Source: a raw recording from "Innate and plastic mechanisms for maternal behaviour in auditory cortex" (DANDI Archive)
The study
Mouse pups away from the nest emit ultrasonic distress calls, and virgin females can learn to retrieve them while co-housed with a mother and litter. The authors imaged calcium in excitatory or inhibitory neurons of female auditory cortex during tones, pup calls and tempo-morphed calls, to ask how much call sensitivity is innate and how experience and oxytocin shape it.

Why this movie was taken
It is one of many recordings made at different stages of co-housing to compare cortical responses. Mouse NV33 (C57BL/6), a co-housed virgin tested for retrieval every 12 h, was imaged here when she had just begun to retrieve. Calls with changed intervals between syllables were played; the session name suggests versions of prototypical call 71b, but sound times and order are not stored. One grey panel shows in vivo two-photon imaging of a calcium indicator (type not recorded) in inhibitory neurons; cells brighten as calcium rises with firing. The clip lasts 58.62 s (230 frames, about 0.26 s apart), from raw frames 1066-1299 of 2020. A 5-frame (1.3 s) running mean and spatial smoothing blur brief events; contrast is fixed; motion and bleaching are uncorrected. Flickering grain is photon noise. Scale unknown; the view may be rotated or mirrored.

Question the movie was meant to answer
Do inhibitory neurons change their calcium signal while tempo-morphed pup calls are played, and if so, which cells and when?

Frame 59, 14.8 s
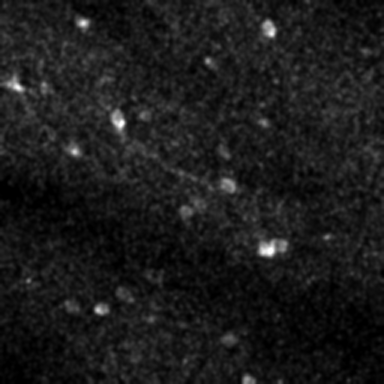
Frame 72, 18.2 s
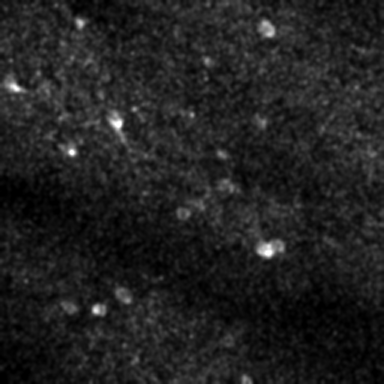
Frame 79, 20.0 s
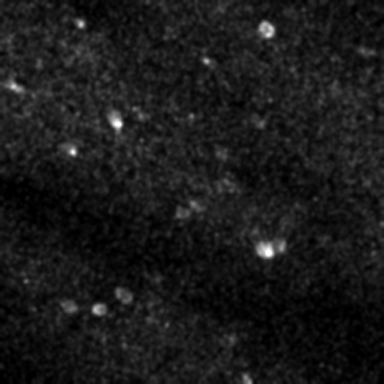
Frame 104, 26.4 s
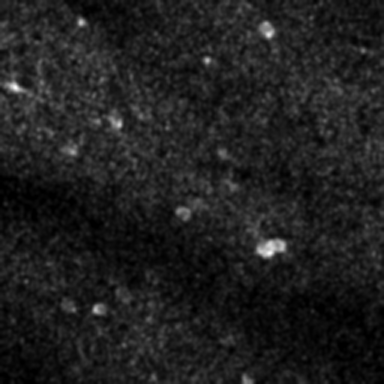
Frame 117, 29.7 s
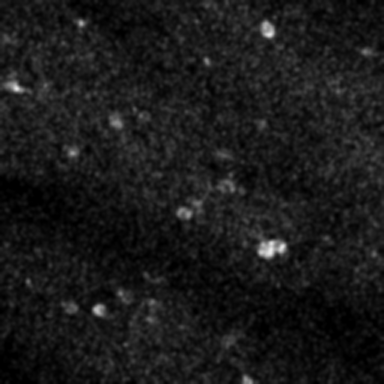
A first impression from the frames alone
Sideways tissue slips recur at nearly equal intervals of about 15.7 s. The notes place slips near 15.1, 30.7 and 46.5 s but do not compare their spacing, which is about 15.6 and 15.8 s. In the sheets, sharp somata sit slightly to one side at 14.8 and 46.8 s, and less so at 29.7 s. Such regular spacing is unexpected for spontaneous twitches. Inference: the slips could be small sound-evoked movements, so the missing trial clock might be recoverable from brain motion. The neuropil peaks near 18.8, 34.0 and 52.2 s follow the slips by about 3.7, 3.3 and 5.7 s. That relation is loose, and neuropil rises are frequent enough that some would fall there by chance. Two intervals cannot establish a period. Rhythmic behaviour or rig movement are alternatives.

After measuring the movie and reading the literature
Three small brain shifts, no proven sound link
The image of this mouse's auditory cortex shifts sideways three times about 15.7 seconds apart, but three shifts cannot prove a rhythm and nothing measured ties them to the sounds, so ordinary small body movements are the likeliest cause.

What cannot be tested comes first: sound times, behaviour video and the full 2020 raw frames are not available here, so the cause of these slips is inferred.

What is seen is clear. The whole field slides sideways three times, by 1 to 2 display pixels, at 15.1, 30.7 and 46.6 s. Every half of the field agrees, so tissue moved rather than cells brightening on one side. The intervals are 15.6 and 15.9 s by centroid. The five-frame averaging broadens the slips but cannot create them; the short excerpt does limit them to three. The first reader's measurement is right.

Regularity is weaker than it looks. Three random events are this even 1-3% of the time, and the pattern was chosen afterwards. With two smaller bumps counted, evenness is p = 0.10. In 907, from the same mouse, slips come at 5.9, 8.2 and 14 s and then almost stop; a 61-frame recurrence there would have been detected in every run. Displacement does not recur at this period in any of five other movies, but only two, 907 and NV28, were quiet enough for that to matter, and motion speed in NV28 is borderline.

Are the slips sound-evoked? Neuropil in two of six movies, both from other mice, repeats every 40 frames (10.24 s), at nearly the same raw-frame phase. The same phase is raised on 5 of 5 cycles in 907, but on only 2 of 6 in the main movie. Raw lengths all equal a multiple of 40 plus 20. I infer a 10.24 s sound cycle and extend it to the main movie, whose own activity does not show it. On that clock the slips begin at phases 2.8, 25.3 and 6.9: no clustering (p 0.82). On a half-cycle they are closer together (p 0.12), which is a point against me but rests on three events. The best control is 907: motion is not locked to 40 frames, and planted slips on three of five trials were always found. NV47 and EV31 also show no locking, but main-size slips on some trials would be missed there. Movements evoked on a minority of trials remain possible.

Activity around the slips does not change significantly (lowest p 0.055).

Twitches, spontaneous or sound-evoked, are known in mouse auditory cortex imaging (also 15, 24). The source article could not be read. Ordinary movement with chance spacing is the most economical account, at about 78%. Registering all raw frames against the stimulus log would settle it.

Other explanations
(1) Sound-evoked movement marking the trial clock: about 10%. For: such movements are known; 20-frame clustering R 0.86, p 0.12; evoked movement on a minority of trials (2 of 6) would be missed (0% detected). Against: 40-frame clustering p 0.82; no lock in 907 with adequate sensitivity. The absence of locking in NV47 and EV31 is weak evidence: main-size slips on 3 of their trials were detected in 0-10% of runs; only doubled slips on all trials were reliably found. (2) Rhythmic behaviour or arousal near 15.7 s: about 8%. For: the two intervals; borderline NV28 speed. Against: three events; none in 907; in three other movies the test is blind. (3) Rig or scanner artefact: about 4%. For: rigid shift. Against: varying size, direction and duration; absent in 907. Not testable further. (4) Calcium change mistaken for motion: under 1%; all half-field registrations agree.

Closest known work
Nearest opened: PMC13326863 (passages): brief whisking bouts with whole-body twitches during mouse auditory cortex imaging, both spontaneous and tone-evoked. Same: brief movements during auditory cortex imaging. Differs: movement measured by camera and wheel; the passages read do not describe brain shift at 15.7 s. PMC9905016 (passages): small stereotyped sound-evoked movements in head-fixed mice; visual cortex electrophysiology. PMC8802326 (passages): fidgets and twitches are ubiquitous in awake imaging; concerns hemodynamics. PMC8387235 (passages): maternal behaviour; no two-photon timing found. PMC5559509 (not opened, abstract): motion shifts the imaging location. Left as new: only the 15.7 s spacing of 3 events, which is not established as a rhythm.

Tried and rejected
Folding main displacement at 60-62 frames gives p 0-0.004, but the period came from the same 3 events, so it is circular. 20-frame folding of main displacement: p 0.31; slip peaks at 7, 8, 10 mod 20 look aligned but Rayleigh on half-rises is p 0.12, and 907 peaks lie at 17, 6, 9. The three largest NV28 peaks share phase 2 mod 20, but its other peaks are spread (20-frame p 0.31). NV47 neuropil also folds at 60 and 61 frames (p 0.012, 0.006); 40-frame folding is far stronger. Neuropil at 40 frames is not significant in main (p 0.42), 907 (0.096), 915 (0.30) or NV28 (0.31). Displacement-neuropil r = -0.09 in main. My earlier use of NV47 and EV31 as strong negative controls for motion locking was withdrawn after a check. The first script failed on a library argument.

